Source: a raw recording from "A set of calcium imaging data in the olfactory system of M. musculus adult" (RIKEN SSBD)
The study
Two-photon GCaMP imaging in living adult mice of olfactory sensory neurons and of mitral/tufted cell dendrites in olfactory bulb glomeruli, under controlled nasal airflow and odor. Series vary airflow rate, odor, dilution, and periodic versus continuous airflow.

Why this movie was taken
It is one trial of many, with valeraldehyde 1:100 and continuous airflow in place of sniff pulses (odor, dilution and airflow are inferred from file labels; the odor may be pulsed). The cells are mitral/tufted, the dendrites inferred; the GCaMP variant is not recorded. Both panels show the same 509 x 24 µm strip, 0.66 µm per pixel. Top: gray fluorescence. Bottom: dF/F against the 47-52 s mean; black no change, red +30%, yellow +80%, white +150% or more, blue -25%, cyan -50%. 207 frames, 0.106 s apart, each the mean of 3 scans, cover 47.0-68.8 s of a 76 s recording. Stimulus times are not recorded; onset near 54 s is inferred from sampled trials of the series. No clock or glomerulus labels are visible. There is no motion or bleaching correction, the blur hides fine detail, the detector offset is not subtracted, and the scale can clip. The trial may be uneventful.

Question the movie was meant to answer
Does fluorescence in this strip change around odor presentation under continuous airflow, and if so where, when and in which direction?

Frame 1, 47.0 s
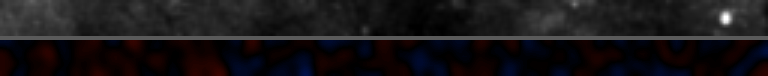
Mitral and tufted cells, the output neurons of the olfactory bulb, are probably at rest here, before the inferred odor onset near 54 s. Each sends an apical dendrite into a single glomerulus, where its tuft receives glutamate from sensory axons that share one odorant receptor. Excitation opens calcium channels and NMDA receptors in the tuft, and GCaMP brightens as it binds the calcium. Periglomerular and short-axon cells restrain the tuft, so in other bulb recordings an odor can raise calcium in some glomeruli and lower it in others.

Sniffing normally delivers odor in pulses and also stimulates sensory neurons mechanically. Continuous airflow removes that imposed rhythm, so this trial asks whether valeraldehyde alone shifts dendritic calcium, and in which glomeruli.

The strip shows dim, uneven GCaMP fluorescence, as expected of neuropil with low resting calcium, and glomerular borders cannot be drawn with confidence. One compact spot, roughly 8 µm across, far outshines its surroundings; it may be a small cell body or an autofluorescent deposit, since brightness alone does not show activity. The dF/F deviations are weak, patchy and of both signs, suggesting noise or slight spontaneous fluctuation, and this frame belongs to the baseline itself.

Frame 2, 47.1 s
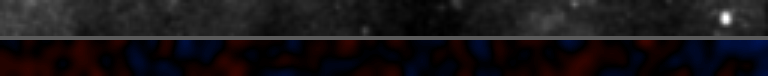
The mitral and tufted cell dendrites show no convincing calcium change over this tenth of a second, which fits tufts at rest before the inferred odor onset. The weak dF/F patches rearrange, and several switch sign between the two frames, while the underlying fluorescence looks the same and the compact bright spot stays put.

That speed is informative, within limits. GCaMP dims only after calcium is cleared and leaves the sensor; fast variants lose half their signal in about 0.14 to 0.28 s in other neurons [PMC10060165], and slower ones take longer. A real dendritic signal should therefore carry over partly from one frame to the next, so small patches that vanish or invert this quickly are more likely photon noise, which strengthens the earlier reading. The tissue beside the bright spot now dips slightly below baseline over a broader patch; inhibition of a tuft could lower calcium, but one frame this weak cannot separate that from noise or a slight shift of the tissue.

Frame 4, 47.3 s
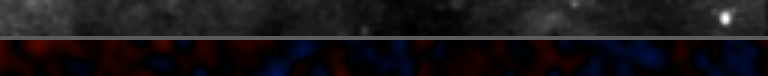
The mitral and tufted cell dendrites still show no clear calcium event, as expected of tufts that have not yet received odor-driven input. The dip beside the compact bright spot fades and returns only weakly and in a different shape, with its outer edge now slightly above baseline. Sustained inhibition of a tuft should give a steadier decrease, so this weakens the inhibition reading and favors noise.

The neuropil at the opposite end of the strip, where resting fluorescence is higher, behaves a little differently: it stays mostly just above baseline throughout, although its finer patches keep rearranging. Persistence is what slow GCaMP would produce if those dendrites held slightly more calcium, perhaps from spontaneous glutamate release by sensory axons. Bleaching or slow tissue drift could give the same small offset, because the baseline is averaged over the following seconds, so this is not yet evidence of activity.

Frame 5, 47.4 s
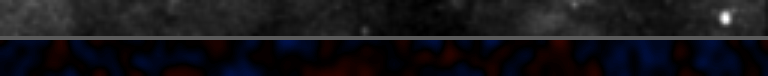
The mitral and tufted cell dendrites still give no sign of an odor-sized calcium event, consistent with tufts before the inferred odor onset. The brighter neuropil far from the compact spot, which had stayed slightly above baseline, now dips below it in several places, and its outermost 50 µm as a whole loses about 3.5% within 0.1 s. The speed does not rule out calcium, because fast GCaMP variants can lose an appreciable part of a signal in that time. The step is larger than the usual 1 to 2% flicker of equally long stretches of tissue elsewhere, so noise alone is an uneasy explanation; a small spontaneous fall in dendritic calcium is possible, but one step cannot establish it. The abruptness does weaken bleaching or slow drift as the source of the earlier offset.

The tissue around the compact spot also stays weakly low: patches at and beside it remain below baseline, though their outlines shift and small areas change sign. Tonic inhibition from periglomerular cells could hold a tuft's calcium down, but a slight focus shift could also dim this region, especially near so bright an object. The decrease is too small to choose between these or to exclude noise.

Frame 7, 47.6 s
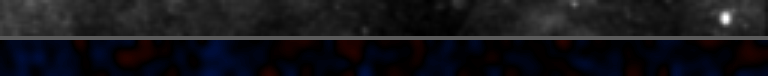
The mitral and tufted cell dendrites remain without an odor-sized calcium event, as expected of tufts still waiting for odor-driven input. The tissue around the compact spot now behaves like the rest. Its dip gives way to patches at or slightly above baseline, then returns only in fragments, all within about 0.2 s. Steady inhibition by periglomerular cells should not lapse and resume that fast, so the tonic inhibition reading loses its main support.

The brighter neuropil at the far end returns to baseline and then falls about 3% below it across its outermost 50 µm, while the rest of the strip averages less than 1% below baseline. This local drop is therefore not part of a strip-wide dimming. It could be a small calcium decrease in the dendrites there, because GCaMP can dim this much in 0.1 to 0.2 s, or an imaging fluctuation at the edge of the field; it is too small and brief to decide. The slight shared decrease elsewhere is near the noise level and need not mean that many glomeruli are inhibited together.

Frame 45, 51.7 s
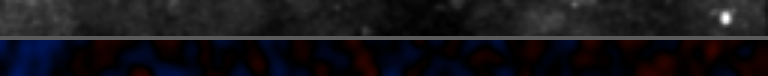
Mitral and tufted dendrites in the outermost 50 µm or so of the strip are probably active already, well before the inferred odor onset, while the other dendrites stay quiet. This brighter neuropil has risen and fallen as one unit over the last 4 s: up to about +9% near 48.5 to 48.9 s, down 8% by 49.3 s, and down about 10% at 51.1 to 51.2 s before most of the loss recovers within one frame. Equal lengths of tissue elsewhere change by only 1 to 3%, including the neuropil next door and the tissue around the compact spot.

Photon noise is independent from point to point and cannot move so wide an area together. The fluctuation also stops at the border where resting fluorescence drops, which suggests one glomerulus cut by the edge of the strip, with sister tufts sharing spontaneous or breathing-linked input. In other work, many tufted cells and some mitral cells follow the breathing cycle at baseline [PMC7378796], and glomerular mitral and tufted signals fluctuate with respiration without odor [PMC7073388]. The unmoved spot argues against a large sideways shift. Uneven illumination at the field edge remains possible, though it would have to end at that border by chance.

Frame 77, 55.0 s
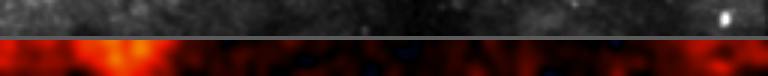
Mitral and tufted cell dendrites now respond, and separate regions do so on different schedules, as expected of glomeruli with different receptor inputs. Around 54.5 s, calcium rises around the compact spot and in a second patch. A third region, about 70 µm wide near the far end, follows within 0.1 s, peaks near +150% in its core at 54.7 to 54.8 s and is still raised but falling at 55.0 s. The timing fits the inferred odor onset; receptor affinity or local inhibition could set the delays. The staggered timing, with the spot fixed, argues against a focus shift. The spot itself barely changes, so it is probably inert, unless the detector saturates there.

Tissue between the active regions dips about 3% until 54.9 s, possibly through lateral inhibition. The third region loses about two thirds of its signal in 0.2 s, so calcium clearance and the sensor are both fast here. The brief response under continuous airflow suggests feedback inhibition, rhythmic drive or pulsed odor.

The outermost neuropil, beyond the third region, keeps its own schedule. It had risen by 11 to 15% at 52.6 and 53.4 s and again at 54.4 s, before the others responded; it then falls to just below baseline as the third region peaks and climbs to about +18% as that region fades. The earlier rises show that it does not need odor to fluctuate. The new alternation could reflect mutual inhibition between neighbouring glomeruli.

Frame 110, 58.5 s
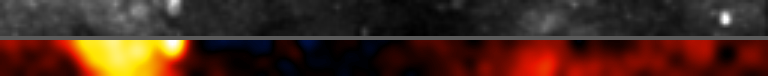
Valeraldehyde's presumed effect continues, with mitral and tufted cell calcium now rising and falling in glomerulus-sized regions about every 0.6 s. The tissue around the compact spot and the second patch rise together with the far-end region at 58.2 s, but fade by 58.4 to 58.5 s. The far-end region peaks about 0.1 s later, at 58.3 to 58.4 s, and stays strongly raised, an order repeated in each cycle so far. Repetition makes rhythmic drive likelier than a single self-terminating response. Its source could be the animal's own breathing, odor pulses or external tufted cells, which burst spontaneously in bulb slices [PMC8664379]; inhibition may set the phase differences.

A compact structure, about 8 µm across, has brightened at the far-end region's border. Its peaks build over the first three cycles, from about +70% to the top of the scale, and its troughs rise from about +20% to about +80%. It is probably a juxtaglomerular cell body, perhaps an external tufted cell, where calcium clears more slowly than in thin dendrites and therefore accumulates from cycle to cycle.

The intervening tissue alternates with its active neighbours, dipping by up to 5% near their peaks and rising by roughly 4 to 9% in their troughs. The outermost neuropil also peaks mostly while the far-end region is low. Lateral inhibition at each peak, followed by release, would give this pattern, although separate glomeruli driven at another phase could do the same. The original spot never brightens with its surroundings, supporting an inert deposit unless the detector saturates.

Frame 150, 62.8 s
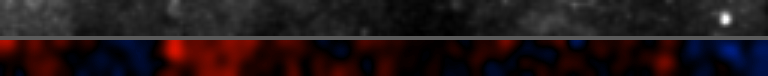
The odor-locked calcium rhythm has stopped in the mitral and tufted cell dendrites. Cycles about 0.6 s apart continued undiminished until a last peak near 60.1 s; the far-end region then fell with a time constant near 0.17 s and was back at baseline by about 60.9 s, where it remains. The abrupt end after full-sized cycles fits odor offset better than gradual adaptation. The second patch dipped about 7% below baseline for a few tenths of a second around 61 s before recovering, as brief inhibition after strong excitation could do. Breathing presumably continues, so breathing alone is probably not enough to drive these large responses, though it could still have paced the odor input.

As the excited regions fell silent, the tissue between them did the opposite. It rose to about +10% at 60.5 to 60.9 s and then declined slowly, staying some 3 to 6% above baseline to the end of this interval, with a brief brightening beside the probable juxtaglomerular cell. Release from lateral inhibition is a good candidate, and some juxtaglomerular neurons elsewhere respond to odor offset [PMC3578271]. The sudden start argues against slow tissue drift as the whole cause.

The probable juxtaglomerular cell still sits near +25%, having faded over more than a second since its neuropil recovered, which supports slow somatic calcium clearance, although continued firing is possible. Tissue around the original spot is below baseline. Post-odor inhibition could contribute, but the spot itself has shifted by nearly 1 µm, with a decrease on one flank and an increase on the other, so tissue displacement is the likelier main cause.

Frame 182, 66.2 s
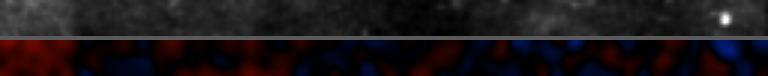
The mitral and tufted cell dendrites that answered the presumed odor have returned to rest, with no odor-sized calcium rise in any region. The probable juxtaglomerular cell falls from about +25% to only slightly above baseline, and the neuropil beside it fades more slowly, to about +3%. This supports slow calcium clearance after firing stops over continued strong firing.

The outermost neuropil still fluctuates as one unit: it jumps to about +17% at 65.4 s, falls below baseline by 65.7 to 65.8 s, and is raised again by 66.0 to 66.2 s. The adjoining far-end region, which carried the largest odor response, stays within a few percent of baseline, so this is not a remnant of the odor-driven rhythm. Swings of similar size occurred in the same outermost tissue before odor, and they now keep no steady beat. Spontaneous or irregular breathing-linked input to a separate glomerulus at the strip's edge is the simplest reading, with local focus or illumination changes less likely.

Around the original spot, the broad dip shrinks, while a persistent decrease on one flank and small rises on the other favor residual displacement over lasting inhibition.

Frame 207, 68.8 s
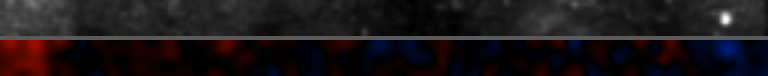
Most mitral and tufted cell dendrites remain near rest, but the outermost neuropil again swings weakly. It is just below baseline at 68.2 to 68.3 s, near baseline until 68.6 s, then raised at 68.7 s and by about 12% across its outer 30 µm at 68.8 s, with small spots near +20%, far below the odor-period peaks of the neighbouring region. This swing matches the spontaneous ones seen in the same tissue before odor in size, so it is better read as that tissue's own ongoing activity than as a residual odor rhythm. Irregular breathing-linked sensory input or intrinsic external tufted cell bursting could sustain it. The adjoining neuropil is slightly raised while the outermost part is low, arguing against a whole-field brightness change, but local focus movement or uneven edge illumination remains possible.

The probable juxtaglomerular cell no longer stands out, as expected once its calcium has cleared. The decrease on the same flank of the original spot persists, again favoring displacement over inhibition. The strong multi-region rhythm therefore remains confined to the inferred odor period, though one trial cannot prove that valeraldehyde caused it.

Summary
Mitral and tufted cells extend apical dendrites into glomeruli, where sensory axons excite them and local interneurons restrain them; GCaMP reports the resulting calcium. From 47.0 to about 54.4 s most of the strip was quiet, but the outermost 50 µm rose and fell as one unit by up to about 15%, probably a glomerulus with spontaneous or breathing-linked activity. At about 54.5 s calcium rose around the compact spot and in a second patch, and the far-end region followed within 0.1 s. Ten peaks followed, roughly 0.6 s apart, the last near 60.1 s. Far-end troughs stayed above baseline, as expected if calcium did not fully clear between bouts. The late cycles were as strong as the early ones and the signal then fell to baseline by about 60.9 s, so odor offset explains the end better than gradual adaptation, although clipping in the far-end core could hide some decline. The tissue between the active regions did the reverse, dipping at their peaks, rising in their troughs, and staying a few percent raised for seconds afterwards. A probable juxtaglomerular cell brightened over the first three cycles and faded with a time constant near 1.7 s. The outermost neuropil's late swings match its swings before odor.

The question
The movie answers this partly. Fluorescence clearly changes during the inferred odor period: from about 54.5 to 60.9 s it rises in at least three regions, most strongly at the far end, where the core reaches or exceeds +150%. Decreases are weak: up to about 5% between active regions at each peak, and about 7% in the second patch just after the last cycle. These fit inhibition without proving it, whereas a tissue shift of nearly 1 µm better explains the late dip beside the original spot. Outside the odor period most tissue is quiet, but the outermost neuropil fluctuates throughout. Without recorded stimulus times, an odor-free control or repeats, the movie cannot prove that valeraldehyde caused the response or what paced it.

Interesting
1. Calcium oscillates at about 1.7 Hz despite continuous airflow. Breathing, pulsed odor or external tufted cell bursting could pace it. The rate does not decide: mice breathed at about 0.8 Hz under anesthesia and with peaks near 1.25 and 3.15 Hz awake in one study [PMC3610170], and at 2 to 4 Hz under urethane in another [PMC7073388]. The rhythm is clear; its source is not. Recording respiration and odor concentration together, then silencing sensory input or tufted cells, would separate these.

2. The far-end region peaks 0.1 to 0.2 s after the other two in all ten cycles. Receptor affinity or local inhibition could set this delay. I am fairly sure of the order, less of its exact size, because the delay is only one or two frames. Faster imaging, several odor dilutions and GABA receptor blockade would test it.

3. The intervening tissue and the outermost neuropil tend to peak when the far-end region is low, and the intervening tissue rises to about +10% when the response ends. Lateral inhibition with rebound, offset-responsive juxtaglomerular cells [PMC3578271], or glomeruli driven at another breathing phase could explain this. Confidence in the alternation is good, in its cause low. Repeated trials, motion correction and GABA receptor blockade would help.

